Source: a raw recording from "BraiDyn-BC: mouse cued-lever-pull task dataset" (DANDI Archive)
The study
Water-restricted, head-fixed mice learned over 15 sessions to pull a lever with the right forelimb after a tone for water, while calcium activity was imaged across the dorsal cortex. The same mice were also imaged at rest and, under anaesthesia, during sensory stimulation.

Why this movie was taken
It is one of the resting recordings, from female VG1-GC#129 (VGluT1-Cre::Ai162, 175 days old), awake and satiated after the day 15 task. No tones or rewards; the lever was free to pull. GCaMP6s in excitatory neurons reports population activity through the intact skull, not single cells. Left panel: blue-excited fluorescence, fixed contrast. Right panel: blue minus violet dF/F against each pixel's 25th percentile in this clip, -5.5% (black) to +28.2% (white); some blood-flow signal remains on vessels. Olfactory bulbs at top, visual cortex at bottom, left hemisphere on the left. The clip is a 59.4 s excerpt, 199 frames about 0.3 s apart, each averaging 9 raw frames, so faster changes are blurred. Scale not recorded. Sensors logged lever pulls at 11.3, 14.3-14.5 and, intermittently, 21.8-29.2 s; licks at 0.5-1.5, 2.3-6.9, 8.1-10.2, 12.7, 22.3-22.6 and 27.7-27.9 s. Body movement was variable until 30 s (2 s means 0.4-3.4 times session average), then 0.1-0.6.

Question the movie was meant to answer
How is activity distributed across the dorsal cortex at rest, and does it vary with spontaneous movement?

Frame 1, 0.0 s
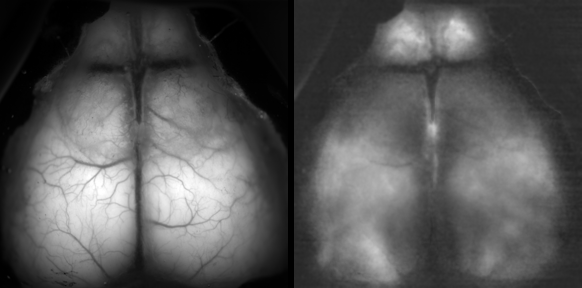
The dorsal cortex of an awake, satiated mouse lies under the intact skull: olfactory bulbs in front, then frontal and motor areas, somatosensory cortex across the middle and sides, and retrosplenial cortex flanking the posterior midline with visual cortex lateral to it. Excitatory neurons carry GCaMP6s, which brightens as spiking and synaptic input raise calcium. Each point pools many cell bodies and much neuropil, and the indicator's slow decay outlasts the spikes. From other work, callosal and thalamic connections tend to make the two hemispheres fluctuate together, while movement and arousal drive broad activation. With no tone or reward here, the test is how activity is organised when the animal itself sets the pace.

The cortex is already regionally active, before the first logged lick at 0.5 s. Both bulbs are well above their own low level, perhaps from sniffing. Somatosensory and adjoining parietal territory is raised most, on both sides; frontal cortex is raised about half as much and retrosplenial cortex least. A posterior strip, probably visual cortex, is stronger on the left (about 17% against 11%), so symmetry is incomplete. Body movement averages 1.5 times the session mean over the first 2 s, so body or whisker movement could contribute, but one frame cannot show that. The bright midline spot follows the sagittal sinus and is probably residual blood-flow signal.

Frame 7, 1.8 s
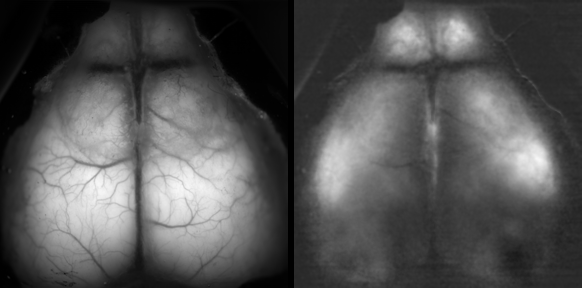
Activity is being redistributed: excitatory populations in lateral somatosensory cortex and the adjoining anterolateral frontal cortex become more active on both sides, while parietal, medial somatosensory and visual cortex quieten. The lateral rise is already under way at 0.6 s and builds to 1.8 s, overlapping the licks logged at 0.5-1.5 s. Its position suits the mouth and face territory, perhaps with part of the whisker field, coupled to anterolateral frontal areas that in other mice help control licking (PMC6859494). Tongue and jaw feedback plus motor drive could therefore produce this band, although whisking or general movement could contribute. It is still climbing 0.3 s after the last logged lick, so slow GCaMP6s decay alone cannot explain its persistence; continued face movement or preparation for more licking is likelier.

The posterior signal fades over the same 1.8 s, most steeply in the last step, as expected if firing has dropped and calcium is clearing; active inhibition cannot be judged here. The bulbs stay high throughout, so they do not follow this cortical switch.

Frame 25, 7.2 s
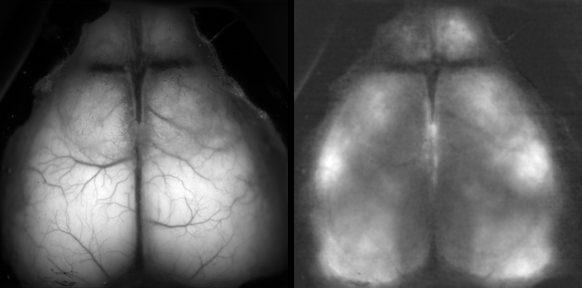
Lateral somatosensory and anterolateral frontal populations stay active on both sides through the 2.3-6.9 s lick bout, strongest around 5.4-6.0 s, when parts reach the display ceiling, then begin to subside by 7.2 s. This second bout strengthens the link with mouth and face movement, although whisking and general movement still cannot be separated from it.

Visual cortex follows a different course. It rises weakly at 3.6-4.5 s, falls back by 5.4 s, and its left side sinks below baseline at 6.6 s. Then it jumps on both sides within one 0.3 s sample, from about 3% at 6.9 s to 16-18% at 7.2 s, while retrosplenial cortex between reaches only about 6%. The burst comes just after the last logged lick, but the end of the first bout brought no such burst, so the end of licking is not a sufficient trigger. Changed visual input, an eye movement or a shift in arousal are possible causes; in other mice saccades drive visual cortex even without retinal input (PMC9534749).

The bulbs, matched at 1.8 s, now diverge: both fade from about 5 s, but the left much further (20 to 7%, against 24 to 16% on the right). Each bulb receives mainly ipsilateral nasal input, so unequal nostril airflow is one guess, but breathing was not measured.

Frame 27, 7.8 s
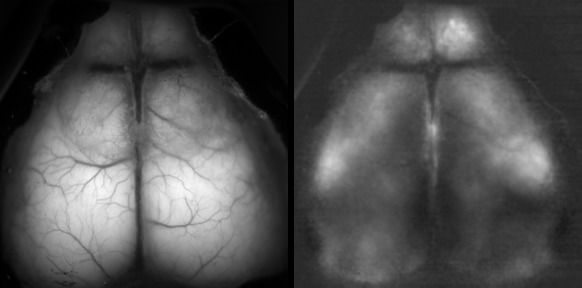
Visual cortex shuts off its brief burst of activity on both sides: most of the signal is gone by 7.5 s, and only a weak remnant, slightly stronger on the left, persists at 7.8 s. Retrosplenial and neighbouring parietal territory also sink. So rapid and bilateral a fall suggests that excitatory firing dropped almost together across these areas, perhaps as a shared visual, eye-movement or arousal-related drive ended, though blood-flow residue could add to the dip.

Lateral somatosensory and anterolateral frontal populations subside more slowly, staying strong at 7.5 s and moderately active at 7.8 s, in the gap between licks logged at 6.9 and 8.1 s. Because visual cortex shed its signal faster with the same indicator, slow GCaMP6s decay alone probably does not explain this persistence; continued jaw, whisker or other face movement may sustain firing.

Both bulbs strengthen while cortex declines. The left partly recovers but the right still leads, so their divergence was partly transient, and their drive remains separate from the cortical pattern.

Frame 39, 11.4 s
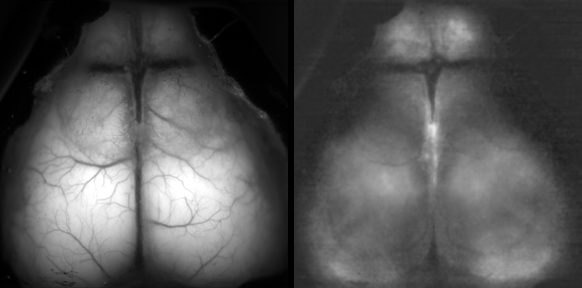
Excitatory activity moves from the mouth-face network to medial somatosensory and parietal cortex as licking gives way to a lever pull. Lateral somatosensory and anterolateral frontal populations dip at 8.4 s, recover to a strong bilateral peak at 9.6 s during the 8.1-10.2 s lick bout, then collapse by 10.8 s. This third bout strengthens their link with licking.

Medial somatosensory cortex, probably limb and trunk territory, does not share that bout: it stays at 5-8% through 10.8 s. It then rises to about 9% at 11.1 s and 14-16% at 11.4 s, around the pull logged at 11.3 s, while anterolateral frontal cortex is near baseline. A right-forelimb pull alone should favour the left hemisphere, so the near-equal rise on the right suggests postural or whole-body movement, or arousal. Retrosplenial cortex also rises from its low, although blood flow may contribute near the midline.

Visual cortex activates at 9.6-10.2 s, mainly on the left, fades, then returns along its posterior edge, now stronger on the right. The bulbs even out by about 10 s as the left recovers, then both weaken.

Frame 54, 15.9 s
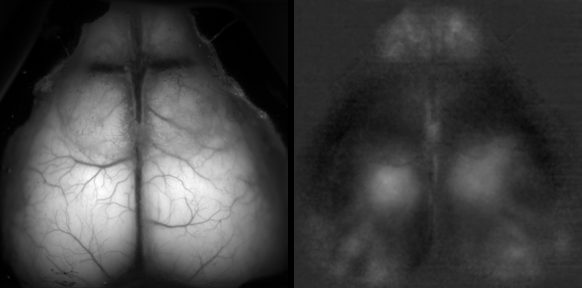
Limb and trunk somatosensory populations, probably, sustain their activity through the second lever pull, then remain the main active sites as the rest of the cortex falls quiet. The paired medial patches hold at about 14-23% from 12.0 to 15.0 s and are strongest together around 14.4 s, overlapping the pull at 14.3-14.5 s. They were already active beforehand, so posture or preparatory movement may contribute alongside limb feedback. The left patch is more compact and brighter, as right-forelimb use might favour, but this lead narrows at the pull, from about 6 points at 13.2 s to 3 at 14.4 s, because the right patch rises. Feedback from the pulling limb alone does not predict that.

Lateral somatosensory and visual areas also join broadly by 12.9 s, near the single lick at 12.7 s, while retrosplenial cortex stays low.

Between 15.0 and 15.9 s most areas collapse, and anterolateral frontal cortex drops below its baseline. Body movement settles at about 16 s (2 s means fall from 2.5 to 0.5), so lost movement or arousal drive is plausible, perhaps deepened by residual blood-flow signal. The bulbs first rise to a peak at 15.3 s while cortex is already sinking, then collapse by 15.9 s. They share the fall, but not its onset.

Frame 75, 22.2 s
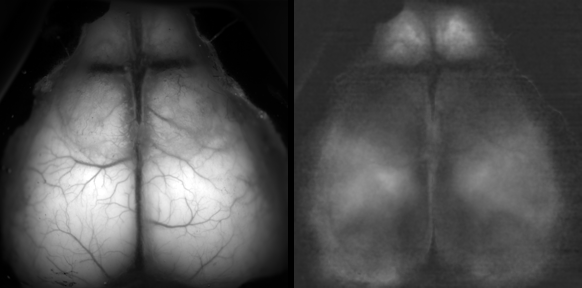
The cortex passes through a quiet state while the body itself is quiet (movement 0.4-0.5 of the session average from 16 to 22 s), then somatosensory populations re-engage without any logged lick. The limb and trunk patches fade by 16.8 s, when lateral cortex is at its lowest, and activity stays weak almost everywhere at 18.0 s. Lateral somatosensory cortex recovers on both sides by 19.2 s, more strongly on the right, and stays active through 21.0 s. No lick was logged between 12.7 and 22.3 s and no pull between 14.5 and 21.8 s. This activity is weaker than during licking (up to about 11% against 25-28%) and anterolateral frontal cortex does not join it, so it is probably not the mouth-face pattern without the mouth. Whisking or internally generated activity is a plausible driver.

Right visual cortex instead sinks far below baseline at 19.2 s and partly recovers by 20.1 s. Reduced visual drive or suppression could explain this, with some blood-flow contribution.

The bulbs, nearly silent at 18.0 s, strengthen by 21.0 s. By 22.2 s, after lever movement starts at 21.8 s, medial limb territory intensifies and activity broadens bilaterally, consistent with movement plus rising arousal and sniffing.

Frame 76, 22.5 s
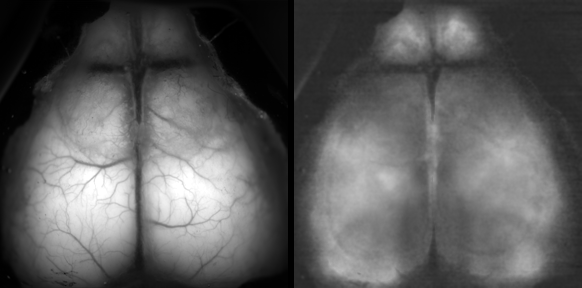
Excitatory populations across most of the dorsal cortex switch on almost together, turning the medial limb-centred pattern of 22.2 s into a widespread bilateral state within one 0.3 s sample. Anterolateral somatosensory cortex, the probable mouth-face territory, rises strongly on both sides as licking begins (logged 22.3-22.6 s) during the strongest body movement of the clip so far (3.4 times session average over 22-24 s). Posterior and posterolateral visual territory also brightens on both sides, and frontal cortex rises more weakly. The left limb patch remains a focus, but its surroundings have nearly caught up.

Licking can explain the face component, but not simultaneous visual recruitment. A shared arousal or whole-body movement signal probably adds to it, although such signals are not uniform: in voltage imaging of other mice, arousal depolarised primary visual cortex at onset but hyperpolarised barrel cortex (PMC5883328). Here, too, retrosplenial and adjoining medial visual cortex lag, so regional organisation survives. The bulbs show no matching jump but have climbed steadily since 21.6 s, from about 4% to 14%, so their activation is graded where the cortical one is abrupt. The midline sinus brightens too, where residual blood flow may contribute.

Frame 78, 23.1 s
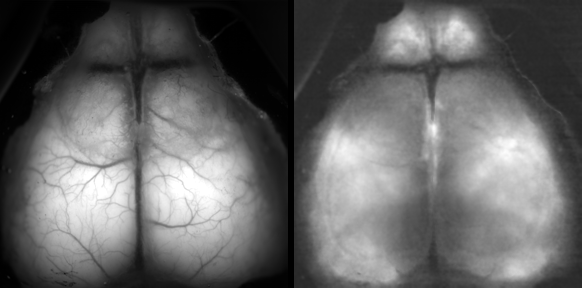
Excitatory populations deepen the bilateral state instead of letting it pass, and the leading focus moves from medial limb territory to the probable mouth-face territory. Anterolateral somatosensory cortex climbs steeply on both sides by 22.8 s and holds that level at 23.1 s, while the left limb patch merges into its surroundings. The last lick of the bout was at 22.6 s, so GCaMP6s accumulation and slow decay may carry part of this plateau; continued face movement and the lever pulls at 22.6 s and from 23.0 s may drive the rest.

Visual cortex strengthens one hemisphere at a time: the left by 22.8 s (13 to 17%) and the right by 23.1 s (9 to 13%). Frontal cortex rises modestly, and retrosplenial and adjoining medial visual areas still lag. This staggering suggests a shared arousal or movement drive acting on areas with different inputs. The bulbs keep climbing at the same steady pace, to about 20%, perhaps through sniffing. The midline brightens in step with the cortex, so residual blood flow or scattered light makes it an unreliable guide to local activity.

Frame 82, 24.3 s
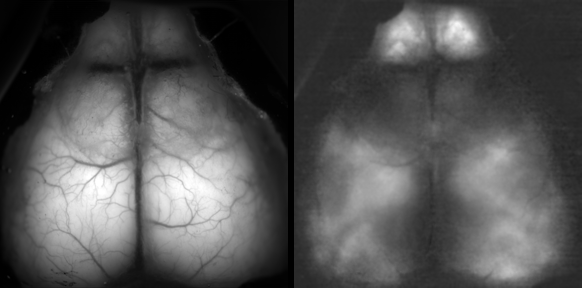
The broad bilateral state breaks up within about a second, and excitatory activity retreats to a smaller set of sensory areas. It holds through 23.4 s. Anterolateral frontal and lateral somatosensory populations then fade from 23.7 s, and by 24.3 s frontal cortex is near baseline, slightly lower laterally than medially. Licking ended at 22.6 s, the lever pull ended at 23.9 s, and body movement drops from 3.4 to 0.7 times session average across 24 s. Loss of movement-related and mouth-face drive followed by calcium clearance fits this order, with a fall in arousal possible too.

The probable limb and trunk patches outlast their surroundings. The left one stands out again by 23.7 s (24% against 19%), during the 23.0-23.9 s pull, as right-forelimb use would favour, but strong activity on both sides again suggests posture or whole-body movement. A focus in right anterior somatosensory cortex also persists, and visual cortex remains active, more broadly on the right, while retrosplenial cortex stays low.

The bulbs peak at 23.7-24.0 s and stay high as frontal cortex falls, so they lag the cortical decline. The midline fades too, where residual blood flow may exaggerate the decline.

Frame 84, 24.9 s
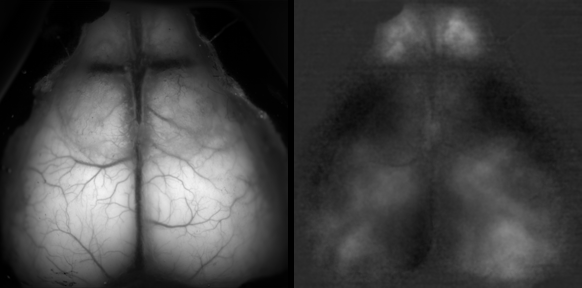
Excitatory activity keeps withdrawing, and visual cortex is left as the strongest cortical site. The probable limb and trunk patches, which had outlasted their surroundings, dim on both sides by 24.6 s and are only weakly active by 24.9 s. No pull is logged after 23.9 s and body movement is now low, so their decline fits the loss of limb and postural drive, with calcium clearing after it.

Visual populations also decline, but less. The left contracts to a compact lateral focus while the right stays broader, so local visual drive may be outlasting a shared movement or arousal signal.

Anterolateral frontal cortex sinks below baseline on both sides, and retrosplenial cortex falls too, lower on the left. Reduced firing is likely, but the delayed rise in blood volume that typically follows broad activation may deepen these troughs.

The bulbs drop mainly by 24.6 s and then level off, still well active, so their separation from cortex was brief and partial.

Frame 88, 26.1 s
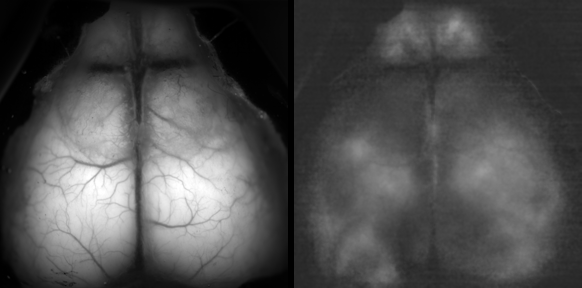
The cortex bottoms out and then re-engages within about 0.6 s, with somatosensory populations leading. Activity sinks almost everywhere until 25.5 s, when lateral somatosensory cortex is below baseline, most deeply on the left, and only shrinking visual foci and faint medial patches remain. The probable limb and trunk patches then recover on both sides at 25.8 s, while the right visual focus still fades. By 26.1 s activity spreads broadly through right lateral somatosensory cortex, but on the left it stays split between a medial patch and an anterolateral focus. Visual cortex returns too, now along its posterior edge on the left.

No lick or lever pull is logged here; the last pull ended at 23.9 s. The recovery therefore starts without any logged action, and postural change, whisking, movement preparation or renewed arousal are likelier drives. In other mice, limb somatosensory activity carries information about self-initiated pulls seconds in advance (PMC9671502). The bulbs dip and recover with cortex, which favours a shared state change, perhaps including sniffing. The midline also flashes at 25.8 s, where blood flow may contribute. Such rapid recovery implies renewed firing, although blood volume may have deepened the trough.

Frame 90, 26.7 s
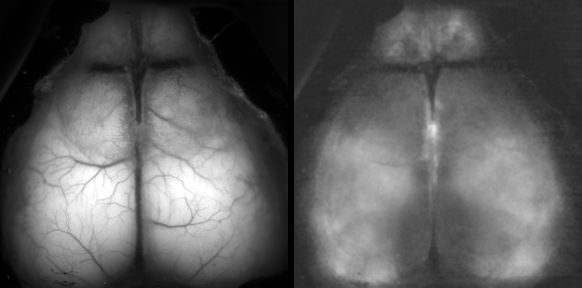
Excitatory populations re-enter a broad bilateral state, mainly because the left hemisphere catches up with the right. At 26.4 s the left medial patch and anterolateral focus still stand apart, though the cortex around them is rising. By 26.7 s they have merged across lateral somatosensory cortex. Fast whisker or limb input could recruit these foci first, with local spread or a shared arousal drive filling the gaps, but at 0.3 s per sample the two cannot be separated.

Visual cortex strengthens along its posterior and lateral edges on both sides. Frontal cortex rises only modestly, and retrosplenial and medial visual areas lag again, as at 22.5 s. No lick is logged here, so this resembling state does not require licking. The lever pull begins only at 26.6 s, when most of the climb is done, so posture, whisking, preparation for the pull or arousal must start it and the pull can at most add to it.

The bulbs brighten by 26.4 s, then ease slightly while cortex keeps climbing. The midline also brightens sharply, where blood flow is likely to contribute.

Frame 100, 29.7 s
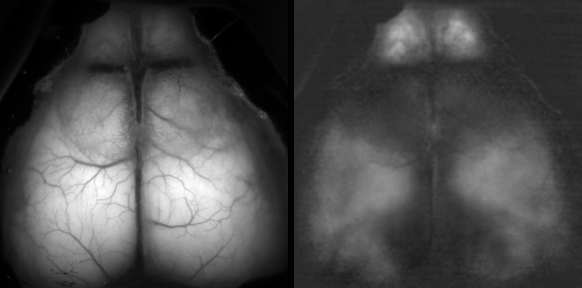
Excitatory populations hold the broad bilateral state for about two more seconds, sagging slightly at 27.3 s between lever pulls (logged to 27.0 s and again from 27.8 s), peak around the next lick bout, then withdraw to somatosensory cortex as lever movement ends. The strongest cortical activity comes at 28.2 s, just after licks logged at 27.7-27.9 s, and is highest in right anterior somatosensory cortex. Neither midline licking nor a right-forelimb pull predicts that side, so left whisker, face or paw input is a possible addition. Retrosplenial and medial visual cortex stay low even here.

Frontal and visual areas weaken from 28.5-28.8 s. By 29.7 s, 0.5 s after the last lever movement, frontal cortex is near baseline, while somatosensory patches remain moderately active on both sides. Loss of movement or arousal drive fits, with continued posture or whisking, or slow GCaMP6s decay, sustaining the remainder.

The bulbs are strongest at 28.8-29.1 s, after the cortical peak, then fall but stay high, perhaps because sniffing follows its own timing. The midline again brightens with the cortex, so it may be vascular or scattered light.

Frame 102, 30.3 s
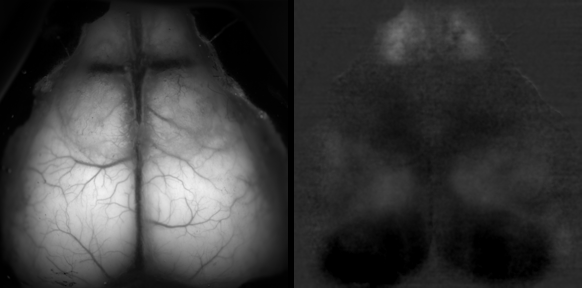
Excitatory activity collapses across the dorsal cortex within 0.6 s, and visual cortex ends lowest, going from weakly active at 29.7 s to the display floor on both sides by 30.3 s. Its decline was already under way by 29.7 s and crosses baseline by 30.0 s, deepest in left posterolateral visual cortex where a small active remnant briefly survives. The trough then spans broad, matching territories that include adjoining medial visual cortex. Firing probably dropped abruptly here and calcium cleared. Residual blood signal may deepen the trough, although its usual slowness fits poorly with this speed.

Somatosensory populations fall just as far, by about 10 points in the limb and trunk territory, but from a higher level, leaving weak paired medial patches, while anterolateral frontal cortex dips slightly below baseline. This coincides with body movement settling at about 30 s, so lost movement or arousal drive is plausible across both. That alone does not explain why visual cortex is driven below its own baseline; eyelid or eye movement, reduced visual input or inhibition are possible additions.

The bulbs weaken too, the right more than the left, but stay above baseline, so the fall is widely shared but unequal.

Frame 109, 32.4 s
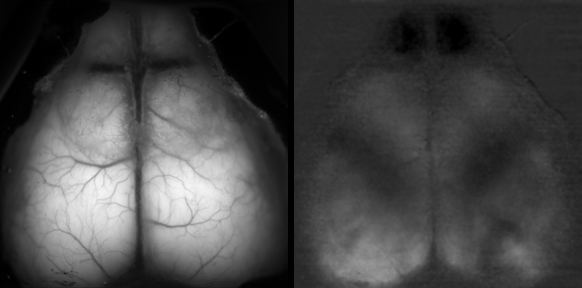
With the body quiet, the cortex reorganises into a pattern nearly opposite to the movement state: frontal and visual populations recover while the somatosensory band between them stays low. The trough spreads at 30.6 s as the last limb and trunk patches fade, so loss of movement-related drive remains plausible. Frontal cortex then rises on both sides and is modestly active by 32.1 s, with no lick or lever pull logged, suggesting internally generated activity of quiet wakefulness.

Visual cortex recovers unequally. On the left, the trough shrinks to a lateral remnant by 31.2 s, and medial populations are active by 31.8 s, before the rest joins. The right stays deeply suppressed until then and recovers patchily by 32.4 s. Local visual input or circuit state must therefore modify any shared drive.

The bulbs sink below baseline, right first, then both deeply, as cortex recovers. Reduced sniffing could explain this, and it argues against one common drive for bulbs and cortex.

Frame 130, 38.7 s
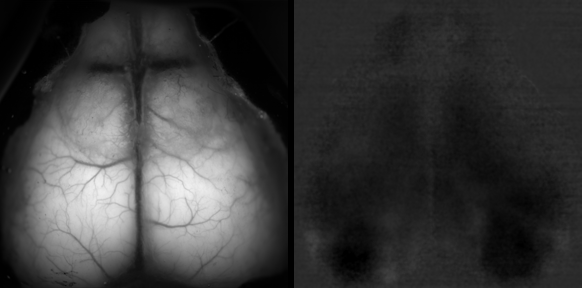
With the body quiet and no lick or pull logged, excitatory populations cycle through regional patterns that recruit parts of the movement network separately. Visual cortex fades by 33.6 s, then anterolateral frontal and somatosensory bands activate on both sides at 34.5 s, at about a third of their level during licking. This probable mouth-face territory therefore does not need licking, although small face movements remain possible.

At 35.4 s left lateral somatosensory cortex, probably whisker territory, becomes the strongest site with no match on the right (about 7% against 1-3%), while the frontal bands persist weakly and paired foci beside the posterior midline, probably retrosplenial, also rise. By 36.6 s the anterolateral bands are stronger again, joined by the paired limb patches. Lateral foci stand out on both sides at 37.8 s as visual cortex sinks. Internally generated activity through callosal and thalamic loops could produce such mostly matched patterns; right-sided whisker input might explain the left-only one.

By 38.7 s nearly all cortex is quiet, visual cortex lowest. The bulbs instead climb from their trough toward baseline, so they still follow a separate course, perhaps breathing.

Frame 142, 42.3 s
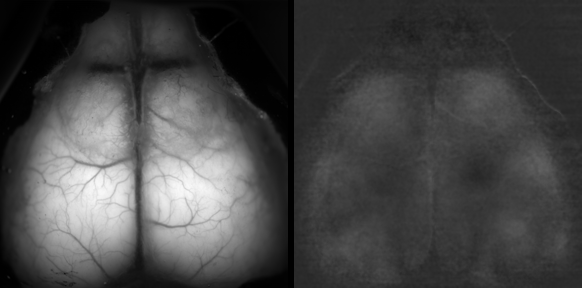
With the body quiet, excitatory populations along the midline become active as a network of their own. Retrosplenial and adjoining medial visual cortex rise on both sides at 39.3 s while lateral somatosensory cortex sinks. By 39.9 s the activity forms paired strips reaching medial frontal cortex, and lateral somatosensory cortex has returned, more strongly on the left. The probable limb patches stay dark islands, fitting absent limb drive. These strips flank a darker sinus, so blood flow there is an unlikely source. In rats, retrosplenial, cingulate and prelimbic cortex often activate together as a putative default mode network (PMC9931216), which these strips resemble; here the same areas lagged during movement. Low arousal is an alternative, because in other mice retrosplenial components were most prominent under anaesthesia and receded toward waking (PMC11116703).

Posterior visual cortex dips at 40.5 s, then lateral visual foci activate through 41.7 s, the right earlier, as the somatosensory band sinks again. By 42.3 s the midline strips have faded, and frontal and lateral somatosensory populations rise on both sides without a logged lick or pull.

The bulbs surge from 39.9 s, peak near 41.1-41.4 s and fall back by 42.3 s, perhaps a sniffing bout, again out of step with somatosensory cortex.

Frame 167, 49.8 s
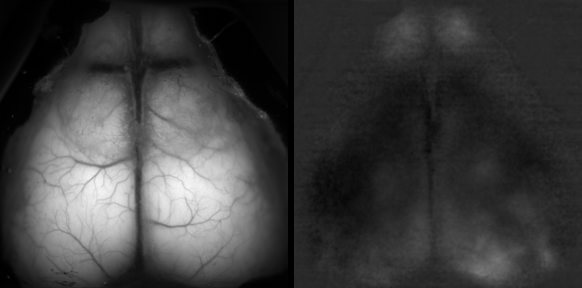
A small stir interrupts the quiet, and excitatory activity then returns to alternating regional networks. Body movement rises to 0.6 times session average over 42-44 s, the highest since 30 s, though no lick or pull is logged. From 42.6 s the bulbs, medial frontal cortex and the probable limb and trunk patches rise together on both sides. The bulbs reach 22-26% at 43.2 s, a level otherwise seen only before 30 s, while the cortex stays well below its movement states. Anterolateral frontal cortex, active at first, drops below baseline by 43.5 s. A small postural movement with sniffing or brief arousal would explain this; limb territory does not need lever use. Which came first cannot be read from 2 s sensor means.

Visual foci dominate by 44.7 s, and weak limb patches return at 45.0-45.6 s with the body still again. The anterolateral bands come back at 46.2 s, and by 47.4 s the strongest activity sits further back in lateral somatosensory cortex. Either a travelling wave or separate recruitment could explain that shift.

Visual cortex collapses on both sides by 46.8 s. Its left medial part recovers by 48.6 s while the right stays suppressed, echoing the unequal recovery after 30 s, but by 49.8 s the right is the stronger side. Local circuit state or visual input probably modifies a shared drive. The bulbs sink below baseline by 46.2 s and rise weakly again at 49.2-49.8 s.

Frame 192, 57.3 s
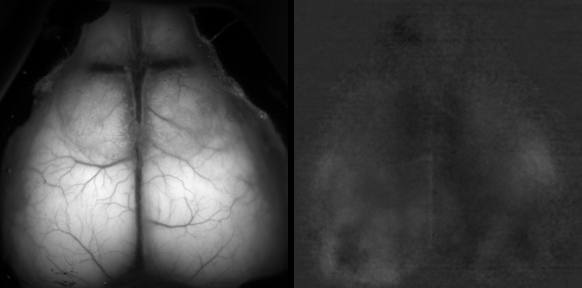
With the body still and no lick or pull logged, visual cortex fires in brief volleys separated by deep troughs. At 50.4 s it jumps to about 15% on the left and 9% on the right, with adjoining parietal cortex, and within 0.6 s it is below baseline on both sides. Paired posterolateral foci follow at 51.6 s and persist more weakly to 53.4 s, while lateral somatosensory cortex sinks and partly recovers. Another volley comes at 57.0 s, again stronger on the left. Such short events suggest a discrete trigger, perhaps an eye movement or a change in visual input, rather than a slow shift of arousal or blood flow; the eyes are not shown.

Between volleys the balance reverses: by 54.9 s visual cortex is low and lateral somatosensory cortex, probably whisker territory, is more active on the left. At 55.8-56.1 s visual and adjoining lateral cortex fall below baseline together, so the two are not strict opposites. Paired retrosplenial strips stay near baseline, again behaving as a separate midline network. Left visual cortex recovers medially first, at 56.4 s, leaving a lateral remnant as after 30 s; this repetition favours a regional circuit property. By 57.3 s right lateral somatosensory cortex leads slightly.

The bulbs dip below baseline at 52.2-53.1 s, surge at 55.5-56.1 s and fall by 57.0 s.

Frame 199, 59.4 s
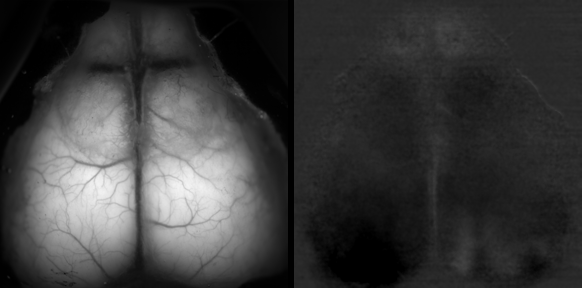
Excitatory populations run through a rapid series of local activations, then left visual cortex shuts down largely on its own. Anterolateral bands rise on both sides at 57.6 s, and by 57.9 s they shrink as paired limb patches and posterior visual foci appear. Most of cortex is quiet at 58.2 s. At 58.5 s visual cortex fires another brief bilateral volley, stronger on the left (about 10% against 5%), with adjoining parietal cortex. Lateral somatosensory cortex recovers weakly by 58.8 s, with no lick or pull logged, so small movements, eye movements or internal loops could drive the sequence.

The volley is over by 58.8 s. Left visual cortex then continues down, to far below baseline by 59.4 s, while the right keeps medial activity and only a small lateral trough. The side that fired more falls further, as local inhibition after the volley might produce; lateralised visual input is an alternative. A shared arousal drop would not predict the asymmetry. It also weakens the idea of a fixed left-first recovery.

The bulbs rise at 57.6-57.9 s, fall by 58.8 s and partly recover.

Across the clip, movement favours broad bilateral activation, whereas rest brings shifting regional networks, often but not always matched across hemispheres.

